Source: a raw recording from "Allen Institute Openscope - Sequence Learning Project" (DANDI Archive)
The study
Head-fixed mice on a running wheel passively watch three 2 s greyscale natural movie clips (A, B, C) during two-photon imaging of four visual cortical areas at two depths each. Random-order sessions come before and after training with fixed A-B-C, to ask whether neurons come to predict a learned sequence and whether this is common to several areas.

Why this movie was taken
It is one random-order session, after 5 training sessions on record, about 40 min in. Awake female mouse 703102, 149 days old, Cux2-CreERT2;Camk2a-tTA;Ai93(TITL-GCaMP6f); posteromedial visual cortex (PM), 249 µm deep. GCaMP6f in upper-layer excitatory neurons brightens when a cell fires. Left: fluorescence, fixed contrast. Right: dF/F against each pixel's median in this clip, 0% (black) to +27% (white); flickering speckle is noise. 142 frames, 0-59.32 s, about 0.42 s apart, each averaging 4 raw frames, so brief events are blurred; motion-corrected, smoothed, 1.2 µm pixels. Onsets (s): B -1.2, C 0.8, grey 2.8-14.8, B 14.8, grey 16.8, B 18.8 and 20.8, A 22.8, grey 24.8-28.8, B 28.8 and 30.8, C 32.8, A 34.8-40.8, grey 40.8-44.9, A 44.9, B 46.9, C 48.9 and 50.9, B 52.9, A 54.9, B 56.9, C 58.9. Running speed 0 throughout.

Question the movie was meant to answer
Does fluorescence in this field change over the minute, where and when, and does any change relate to the clips or grey screen?

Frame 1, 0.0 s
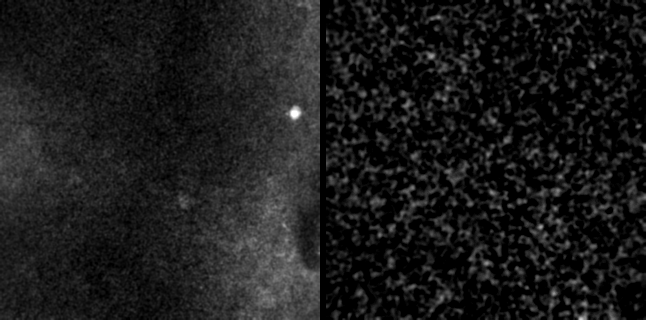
The excitatory neurons of upper-layer PM are mostly quiet in this first frame, although clip B has been playing for about 1.2 s. Relative to the clip median, dF/F shows only fine speckle and no convincing soma-sized transient; a tiny bright point at the bottom edge is too small and too close to the border to call a cell.

PM is a higher visual area that receives input from V1 and other visual and associative regions. When these neurons spike, calcium enters through voltage-gated channels and binds GCaMP6f, which brightens within tens to hundreds of milliseconds and fades more slowly. Axons and dendrites between the somata add a diffuse neuropil signal that reports pooled local activity.

Here that haze dominates and is uneven, and few somata stand out, as expected if most cells have low resting calcium. One compact, very bright body lies near the lateral edge of the field without a matching dF/F signal, so it is steady: perhaps a calcium-loaded or indicator-filled cell, or autofluorescent material. The dark oval below it is probably a blood vessel.

With the mouse stationary, running cannot drive changes. The minute tests whether cells or neuropil follow the clips, the grey screen, or internal state.

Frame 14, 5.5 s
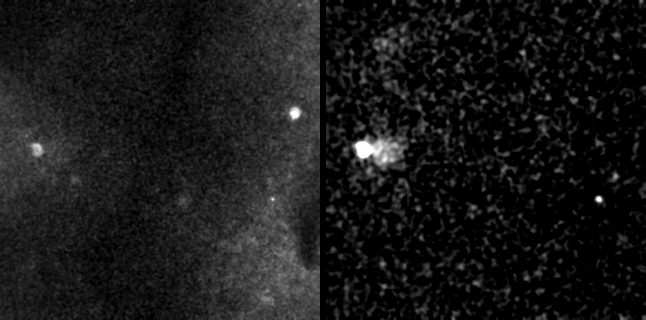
Several excitatory neurons fire briefly during the clips, and a stronger, longer discharge then begins in another cell after the screen goes grey. A lower-field soma on the vessel side is up about 20% at 0.4 s, 1.6 s into clip B, and again at 2.1 s, 1.3 s into C, with a smaller site near it. A soma touching the steady bright body rises to about 20% at 1.7 s in C, fades, then doubles that at 2.9 s as grey begins, with weaker sites at the field edge. Each is gone within about a second or two, as expected after short bursts.

On the opposite side, another neuron rises from about 3.4 s. Its soma reaches about 43% at 4.6 s, dips at 5.0 s and jumps to about 68% at 5.5 s, so at least two bursts probably add calcium before the first load is cleared. A weaker, diffuse patch beside it brightens too, probably neuropil, its own dendrites, or an out-of-focus neighbour. Near the vessel, a point too small for a soma is faint at 1.3 and 4.6 s and bright at 5.5 s, perhaps a bouton or dendritic spot.

The grey discharge could be a delayed response to C ending or spontaneous firing; one event cannot tell.

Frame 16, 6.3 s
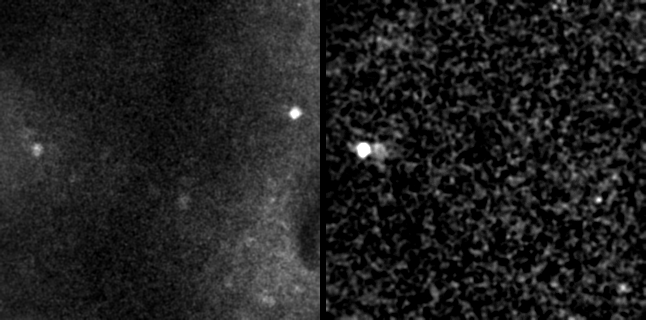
The active neuron has passed its peak and its calcium is falling, probably because firing has slowed and pumps and exchangers are now clearing calcium faster than spikes add it. Its soma dims in raw fluorescence from 5.5 to 6.3 s. It stays above the dF/F ceiling, so its remaining amplitude cannot be read there, but its saturated area shrinks.

The diffuse signal beside it collapses sooner, leaving a faint, roughly soma-sized remnant. Thin processes clear calcium quickly because they have much membrane for their volume, so the lost part fits neuropil or dendrites; the remnant could be an out-of-focus neighbour.

The point near the vessel also fades. Another small spot just beyond it flares at 5.9 s and is gone by 6.3 s, while one near the lower corner on that side lingers weakly: probably brief events in separate processes. Background dF/F rises slightly across much of the field, perhaps weak neuropil activity, though a small focus shift could do this. Grey has been constant since 2.8 s, so no stimulus change marks these events.

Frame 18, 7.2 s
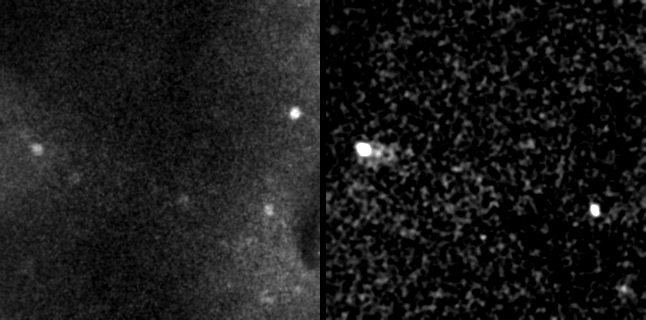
A second excitatory neuron, near the vessel, starts firing while the first stays active. Its soma goes from baseline at 6.3 s to about 31% by 6.7 s and 36% by 7.2 s, above the dF/F ceiling and plain in raw fluorescence. The abrupt start fits a burst, and the small further gain suggests spikes are still arriving at 7.2 s. A weaker spot beside it, joined by a faint bridge, flares at 6.7 s and is gone by 7.2 s: perhaps its dendrite, or a neighbouring process.

The first neuron fires again rather than simply recovering: its soma falls to about 39% at 6.7 s, then climbs back to about 51% at 7.2 s, and the diffuse patch beside it spreads again. A calcium load that was only being cleared could not rise like this, so spiking has resumed or continued.

Background dF/F falls again by 7.2 s, so the earlier rise was transient, and the first soma brightens against that fall. With grey unchanged, the two overlapping events look more like spontaneous activity than a time-locked response.

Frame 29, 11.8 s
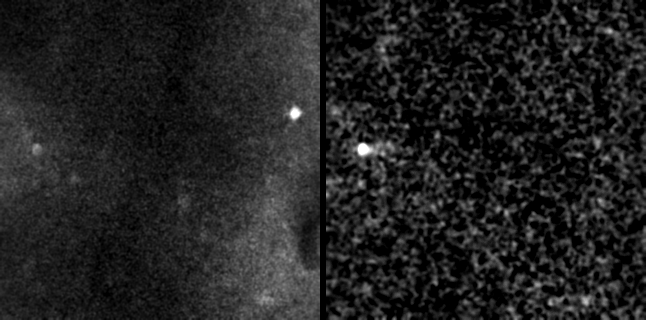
The first excitatory neuron fires in separate bouts rather than in one long discharge. Its calcium falls from about 51% at 7.2 s to 14% at 9.3 s, turns up at 9.7 s, jumps to about 69% by 10.1 s and is falling again at 10.9 and 11.8 s. The diffuse patch beside it fades and returns in step, and at 10.1 s includes a bright streak touching the soma. This repeated coupling favours the cell's own dendrite or closely co-active neuropil over an unrelated neighbour.

The neuron near the vessel gains calcium until 7.6 s, then decays over about two seconds and is lost in the noise by 10.1 s, as expected if its burst ended and calcium was cleared. Other sites take turns: one between mid-field and that neuron at 8.8-9.3 s, then a compact, possibly somatic spot in mid-field at 10.5-10.9 s, gone by 11.8 s. The small point near the vessel that flared at 5.5 s flares again at 10.9-11.4 s in the same place, so it is a fixed structure with its own recurring signal.

The screen stays grey throughout, so the renewed burst is probably spontaneous or driven by internal state, not by a clip.

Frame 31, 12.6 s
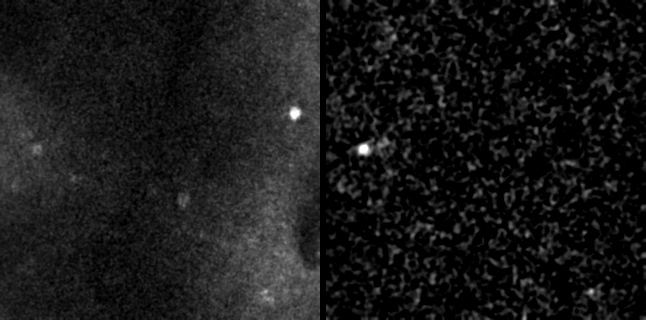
The first excitatory neuron is coming down from its second bout, but slowly. Its saturated core shrinks only a little from 11.8 to 12.6 s and its soma dims in raw fluorescence, yet it stays near the dF/F ceiling about 2.5 s after the burst was seen at 10.1 s. Calcium removal alone would usually bring GCaMP6f down faster, so occasional spikes are probably still topping it up, although a very large burst could also leave a long tail. The patch beside it weakens but does not vanish.

Background dF/F falls across most of the field in two steps, so pooled neuropil activity may be quietening; a slight focus shift could do the same. A small spot near the active soma, faint at 11.8 s, is clearer at 12.2 s and gone by 12.6 s, perhaps a brief event in a process.

A mid-field soma appears as a faint ring, as expected when GCaMP6f is excluded from the nucleus, but has no clear dF/F transient. No second cell joins in, and the screen is still grey.

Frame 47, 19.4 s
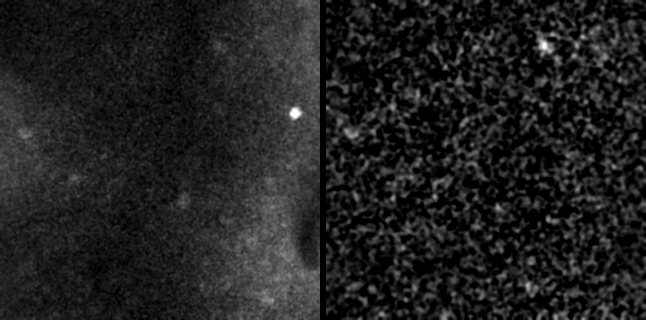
The first excitatory neuron stops firing while the screen is still grey: its soma is only weakly above baseline at 13.9 s and lost in the noise by 14.7 s, just before clip B, so the clip did not silence it. Meanwhile a broad patch without a clear soma brightens at 13.9 s and lingers at 14.7 s, probably neuropil or an out-of-focus cell. The small point near the vessel flares a third time, at 13.5-14.3 s, again in grey.

From about 0.3 s into clip B, a compact, possibly somatic site toward the lower edge brightens, peaking at 16.0 s, 1.2 s into the clip, and it is silent again by 17.2 s. The same site had flared in clip C at 2.1-2.5 s, so B is not its only trigger. A different cell-sized site is already bright at 18.9 s, within about 0.2 s of the next B's onset, and stays so at 19.4 s; that leaves little time for visual drive. A weaker soma near the first neuron joins at 19.4 s, while the lower-edge site is only weakly raised at 18.9 s.

Background dF/F is also higher during both Bs than in the grey between them. This hints at visually driven neuropil, but similar rises occurred during grey, and stray screen light or focus shifts could contribute.

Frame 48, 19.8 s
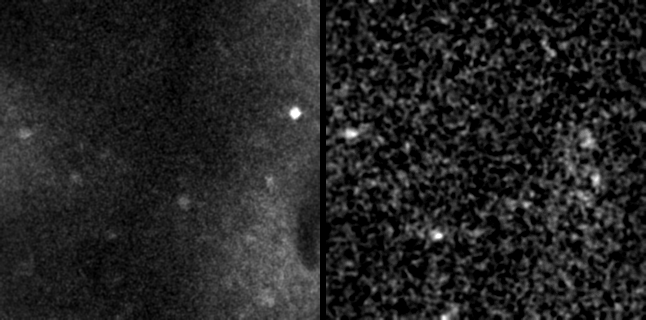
About 1 s into clip B, activity in PM passes to several new sites at once, giving the most widespread response so far. Near the vessel, two compact sites, at least the lower one probably somatic because it also appears in raw fluorescence, rise from noise between 19.4 and 19.8 s. Diffuse signal around them brightens too, so local neuropil or out-of-focus cells are probably co-active, perhaps through shared input.

The weaker soma near the first neuron climbs further, so it is probably still spiking. A compact site below mid-field and another at the lower edge also switch on. Meanwhile, the site that was bright at 18.9 and 19.4 s drops to a faint remnant, suggesting a short burst rather than sustained firing.

The phase is close to that of the site that peaked 1.2 s into the previous B and could reflect shared visual drive. That site itself is near baseline now, however, so a common phase does not yet mean a repeat by the same cell, and spontaneous co-activation remains possible.

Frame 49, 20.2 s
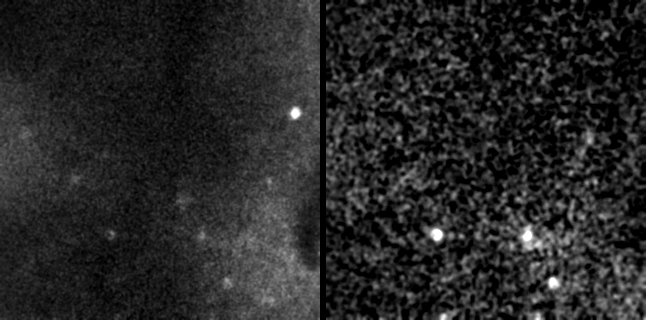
About 1.4 s into clip B, firing in PM passes to a different small group of excitatory neurons. Two cells in the lower half of the field, on the vessel side, jump from near noise to about 20% between 19.8 and 20.2 s and now show in raw fluorescence, so each probably fired a short burst. The lower of the two is the same site that peaked 1.2 s into the previous B, the first repeat by one cell at a similar moment of the clip. The site below mid-field strengthens too, and its small raw ring supports a soma with indicator-free nucleus. Diffuse signal beside the upper of the two cells probably reflects its dendrites or co-active neuropil.

Meanwhile, the soma near the first neuron falls into noise and the pair near the vessel leaves only a faint remnant. Such fast loss suggests few spikes. Background dF/F peaks in this frame, so cells are falling while the field as a whole brightens, which argues against a focus shift as the cause.

The sequence could follow changing clip content, and the repeat favours this for one cell. Two presentations are too few, and that cell also fired during C, so chance overlap remains possible.

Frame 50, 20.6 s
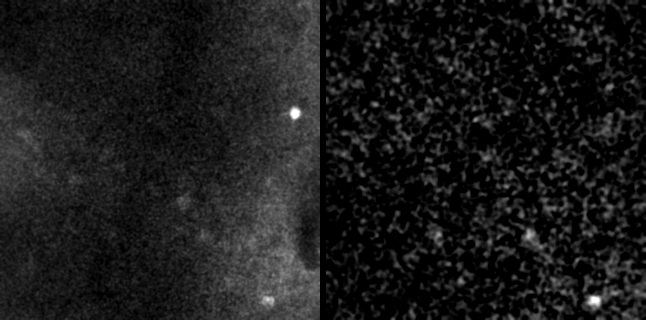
The group of neurons that fired about 1.4 s into clip B goes quiet together, and a different cell takes over before the clip ends. All three fall from the dF/F ceiling to faint remnants between 20.2 and 20.6 s, the one nearest the lower edge almost to noise. GCaMP6f can fade this far in 0.4 s after only a few spikes, so these were probably short bursts.

Meanwhile a neuron near the lower corner, below the vessel, jumps from noise to the ceiling and brightens in raw fluorescence, where its body was already faintly visible. This is a fresh burst at an existing soma.

Background dF/F also drops across the field, by nearly 4% of total fluorescence in one frame, perhaps because pooled neuropil activity ebbs late in the clip. The resting cell bodies look equally sharp before and after, so a focus shift is not the likelier cause. The next B, at 20.8 s, can test whether any of these cells repeats.

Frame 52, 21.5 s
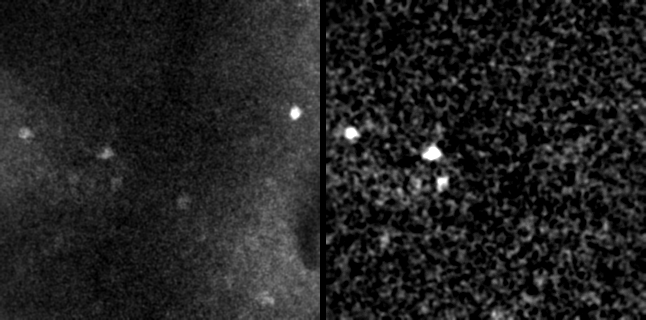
Three excitatory neurons on the side of the field away from the vessel fire almost together about 0.7 s into the repeated clip B. Two reach about 30% and 47% between 21.0 and 21.5 s and brighten as compact somata in raw fluorescence, so each probably fired a burst within that step. The third, smaller signal may have begun slightly earlier, since a weak spot appears close to it at 21.0 s. Background dF/F rises around them, perhaps from active neuropil.

The outermost of the three is the soma beside the first neuron that was active 0.6 to 1.0 s into the previous B, so one cell has now fired in the same part of two consecutive Bs. Its two companions were silent then. Shared visual drive is therefore plausible for that cell, with variable strength, while the trio as a group has not repeated.

The neuron near the lower corner falls to a faint remnant by 21.0 s and into noise by 21.5 s, consistent with a short burst. Background dF/F sagged further at 21.0 s before rebounding, but such strong, local rises are better explained by spiking than by focus. The late-firing cells remain untested, because this B has not reached their phase.

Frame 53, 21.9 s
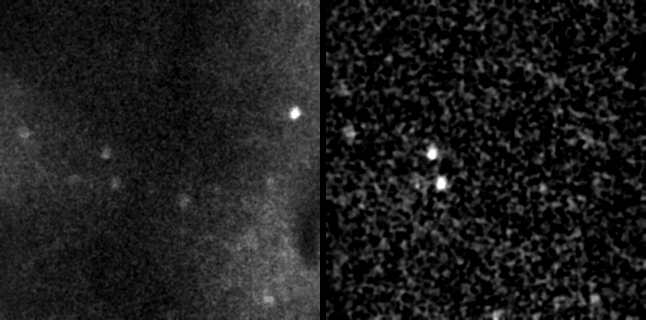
The three excitatory neurons that fired together about 0.7 s into this clip B now part ways, so their bursts probably differed in length. The outermost drops from the dF/F ceiling to a faint remnant by 21.9 s and dims in raw fluorescence, as expected after a few spikes. The middle soma stays saturated but smaller and dimmer in raw signal. Its sideways extension disappears, fitting a dendrite or adjoining neuropil that clears calcium faster. The third, weakest before, grows to a compact, saturated soma, so it probably kept spiking or began slightly later.

The neuron near the lower corner rises weakly above noise, too little to call a second response.

About 1.1 s into this B, the pair near the vessel that fired at a similar phase of the previous B remains silent. That weakens the idea of a reliable, clip-locked response there, although adaptation or trial-to-trial variability could also suppress a repeat.

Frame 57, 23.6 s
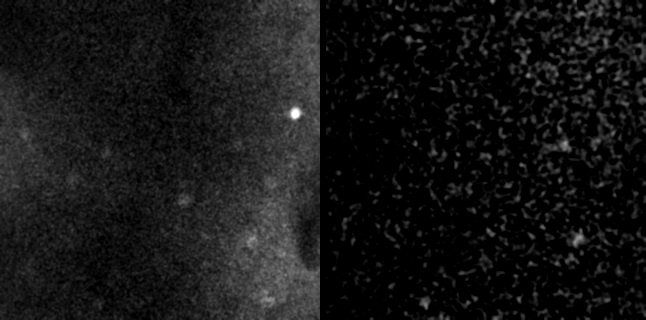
The neurons recruited by clip B drop out one by one, and a different excitatory neuron fires as clip A begins. The third cell of the trio goes from the dF/F ceiling to noise by 22.3 s, so its burst was probably short. Its close neighbour, the middle cell, fades gradually until 23.6 s, as expected for a larger calcium load or a few late spikes. Such contrast between neighbours argues against focus as the sole cause.

The cells that fired 1.4 to 1.8 s into the previous B show no matching bursts at 22.3-22.7 s, weakening the idea of a reliable clip-locked sequence. Instead, an elongated site and one at the lower edge flare at 22.7 s.

About 0.3 s into A, a soma between mid-field and the steady bright body jumps to the ceiling and appears in raw fluorescence, then nearly vanishes by 23.6 s: a brief burst, perhaps an onset response, untested until A repeats. Background dF/F then falls most away from the vessel, fitting quieter neuropil or a slight tilt or focus shift.

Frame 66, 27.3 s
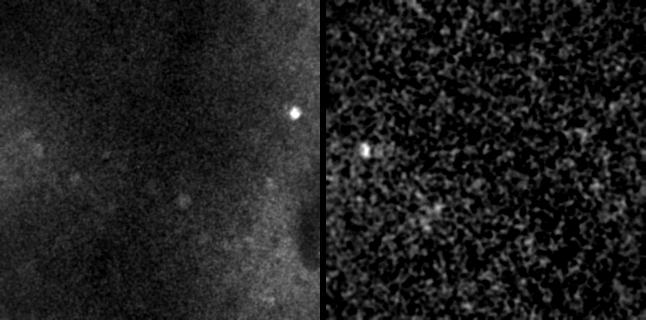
The first excitatory neuron probably resumes firing, again during grey. Its position and the diffuse patch beside it suggest the same cell. It is silent through late clip A and at 25.2 s, 0.4 s into grey, but its soma is up by 25.7 s and near 38% by 26.1 s, bright in raw fluorescence. The patch rises with it, again fitting its dendrites or tightly coupled neuropil. Both then fade through 26.9 and 27.3 s, the patch to near background, as calcium is cleared or spiking dwindles.

Other cells fire briefly beyond the steady bright body, on the side away from the vessel: one at the field border at 24.0 s, 1.2 s into A, and another twice in grey, at 25.7 and 26.5 s.

The first neuron's earlier onset also came about 1 s after grey began, so release from clip-driven suppression or an offset response is possible. However, its second bout began mid-grey, and it did not fire in the 16.8 s grey, so internal state remains plausible.

The sharp point near the vessel flares again at 26.9 s. It lies exactly where it did at 5.5, 10.9 and 13.9 s, so it is a small fixed structure, about half a soma wide, probably a bouton cluster or dendritic segment. By 27.3 s neuropil may be rising weakly toward the lower mid-field, without a clear soma.

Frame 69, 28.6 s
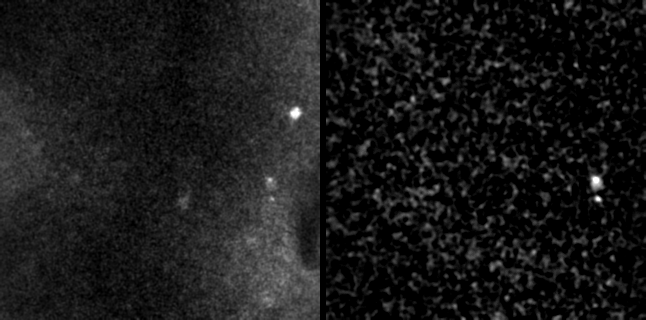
Firing in PM passes from the first excitatory neuron to a soma beside the vessel. The first neuron's soma shrinks to a smaller bright spot at 27.8 s and sinks to noise by 28.2 s, so this bout probably ended while grey continued and calcium was cleared. The possible neuropil rise in the lower mid-field never becomes a clear event.

At the vessel, the upper site is perhaps faintly raised from 27.3 s and reaches about 25% at 28.6 s, standing out as a soma in raw fluorescence. The smaller spot below it is the recurring point, which flared at 5.5, 13.9 and 26.9 s while this soma was quiet, so it is unlikely to be simply this cell's dendrite; a separate process that happens to be co-active fits better. Background dF/F falls as they brighten, which favours local spiking over a general brightness change.

Clip B starts only at 28.8 s, probably too late to explain this, though frame averaging blurs the boundary. The soma matches the lower of the two vessel-side sites active at 19.8 s during B, so the same cell can fire both in a clip and before one, which weakens its link to B. With random order, one event cannot show anticipation.

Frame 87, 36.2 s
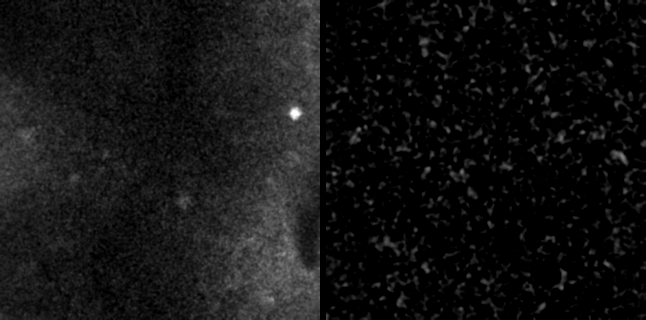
Clip B again coincides with activity in several parts of PM. The vessel-side soma keeps gaining calcium across B's onset, reaching about 59% at 29.0 s, then decays to 22% by 29.9 s, so most of its later signal is a calcium tail. Its small companion has gone by 29.9 s, as expected for a thin process. A lower-edge site is active 1.1 s into B, but it lies apart from the sites that fired 1.2 to 1.4 s into the Bs at 14.8 and 18.8 s, so it is not their repeat.

Members of the trio from 21.5 s fire again, now separately. The outermost rises at 30.7 s, late in this B. The third fires at 31.6 s, 0.8 s into the next B and close to its earlier phase of 0.7 to 1.1 s, which makes a response to B plausible for that cell. The middle cell fires from 0.4 s into C and peaks at 33.7 s; the outermost follows at 34.1 s with about 45%, its strongest event yet. Both are in noise by 34.9-35.3 s. Shared input across these neighbours fits, but two of them are plainly not selective for B.

During A, background dF/F sinks across the field by 36.2 s, suggesting quieter neuropil or a slight focus shift.

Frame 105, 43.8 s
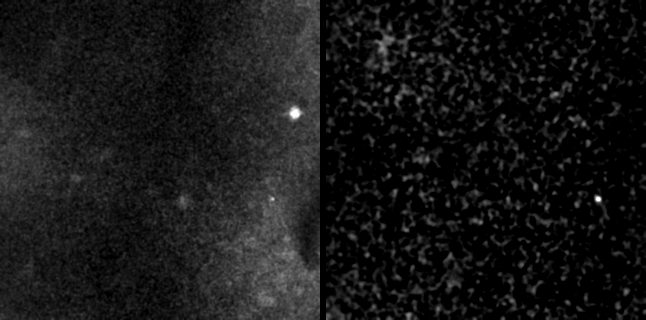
PM stays mostly quiet through two further clip As and into grey, and the first excitatory neuron does not resume firing. Its soma stays at baseline throughout the first 3 s of grey. Its earlier bouts lasted long enough that one like them should have shown, so this weakens my suggestion of an offset response or release from suppression and favours internal state.

About 0.6 s into the second A, a compact site between the steady bright body and the vessel brightens, with a faint counterpart in raw fluorescence, and is gone by 38.7 s. A broader signal returns at almost the same place at 40.4 s, 1.6 s into the third A: probably a few spikes each time in a small or partly out-of-focus cell, or in two close neighbours. The different phases give little reason to call it locked to A. The onset burst seen in the earlier A does not repeat in any of these three.

Background dF/F recovers, most on the vessel side at 40.0 s, perhaps from neuropil activity or a focus change. The sharp point near the vessel flares again in grey, from 42.9 s and still at 43.8 s. Lasting over several frames in its usual place, it is a real small structure, perhaps a bouton or dendritic spot.

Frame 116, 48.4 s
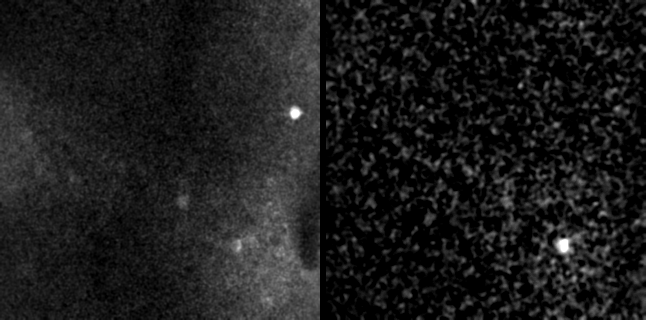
A single excitatory neuron in the lower field, on the vessel side, fires late in clip B after a quiet clip A. Its soma is in noise at 47.5 s, up about 11% at 48.0 s and 29% at 48.4 s, 1.5 s into B, standing out in raw fluorescence. Surrounding dF/F also rises, perhaps from co-active neuropil. This is the soma that fired at 0.4 s, 1.6 s into the first B, so one cell has now responded twice at nearly the same moment of the clip. It stayed silent at that phase in the five Bs between, and it also fired in C at 2.1 s. A response to late B content with many failures is plausible, as movie responses in mouse V1 are sparse and vary strongly between trials (PMC8397750), but two matches could be chance. The cells that fired 1.4 s into the B at 18.8 s are different ones.

During A, background dF/F falls by 46.3 s, as in two earlier As, so quieter neuropil deserves more weight, though focus drift remains possible. The earlier onset burst does not visibly repeat.

A diffuse patch far from the vessel persists through late grey and fades by 45.4 s, probably neuropil. The vessel-side point dims gradually to a weak remnant at 44.6 s.

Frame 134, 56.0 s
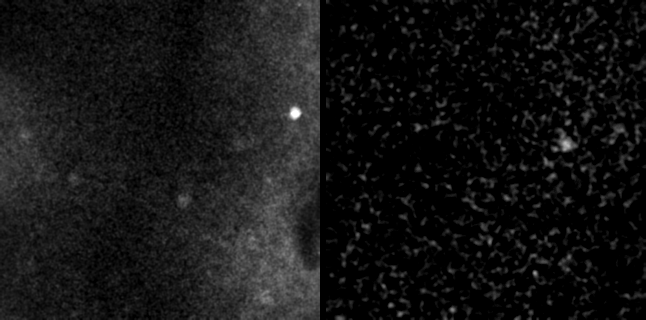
Firing in PM stays sparse and passes between single cells as the clips change. The lower-field neuron that burst late in clip B keeps a 20% signal until 49.2 s, falls to 9% at 49.6 s, then fires again at 50.1 s with about 33%, 1.2 s into C. It also fired 1.3 s into the first C, so this soma has followed late B and mid C twice; it is silent in the next C. Early in C, at 49.2 s, the middle cell of the earlier trio fires for a single frame. A site closer to the vessel peaks at 50.5 s, 1.6 s into C, and is nearly gone by 51.7 s.

A small soma below the steady bright body is already bright at 53.0 s, within about 0.2 s of the next B's onset, and is silent by 54.7 s. The third trio cell rises weakly 1.0 s into this B, near its earlier phase. At 56.0 s, 1.1 s into A, a broader, dimmer site about one soma-width from the small soma is active. It lies within a few micrometres of the cell that fired 0.3 s into an earlier A and is probably the same one, but it was silent in the four As between and now fires later, so locking to A is weak.

Background dF/F is low during this A too, but had already dropped in B, so A alone cannot explain it; focus drift remains possible.

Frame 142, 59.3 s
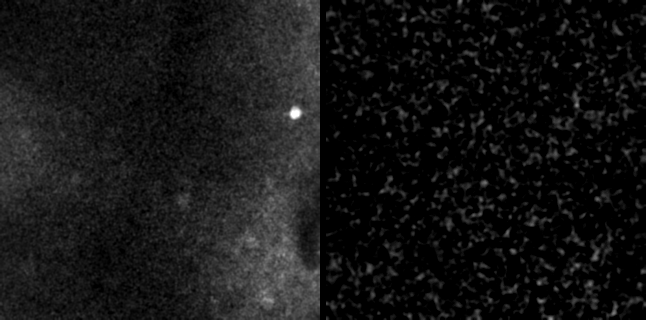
The active cell below the steady bright body stops firing early in clip B: it is weaker by 56.4 s, late in A, and in noise by 57.2 s, as calcium is cleared. No other excitatory neuron clearly takes over.

About 0.7 s into clip B, at 57.6 s, background dF/F instead rises across the field, most on the vessel side, then ebbs through 58.1 s and is low by 58.9 s. This is now a consistent pattern: in all nine Bs of the minute the field is above its slow trend 0.5 to 1.5 s after onset, by about 1% of total fluorescence on average, whereas A brings a dip. The change is larger where the tissue is brighter, as expected of indicator signal and not of even screen light. B-driven neuropil is therefore the likeliest reading; in V1, neuropil follows visual stimuli more reliably than neighbouring somata (PMC5519560). Comparable rises in grey show that internal state also moves it.

No lower-field or lower-edge soma fires at its earlier phase in this B, and at 0.4 s into C none responds.

Over the minute, firing was sparse and moved between cells. No soma fired in most presentations of a clip, though a few recurred at similar phases, and the longest bouts came during grey, probably reflecting internal state. One minute cannot test sequence prediction.

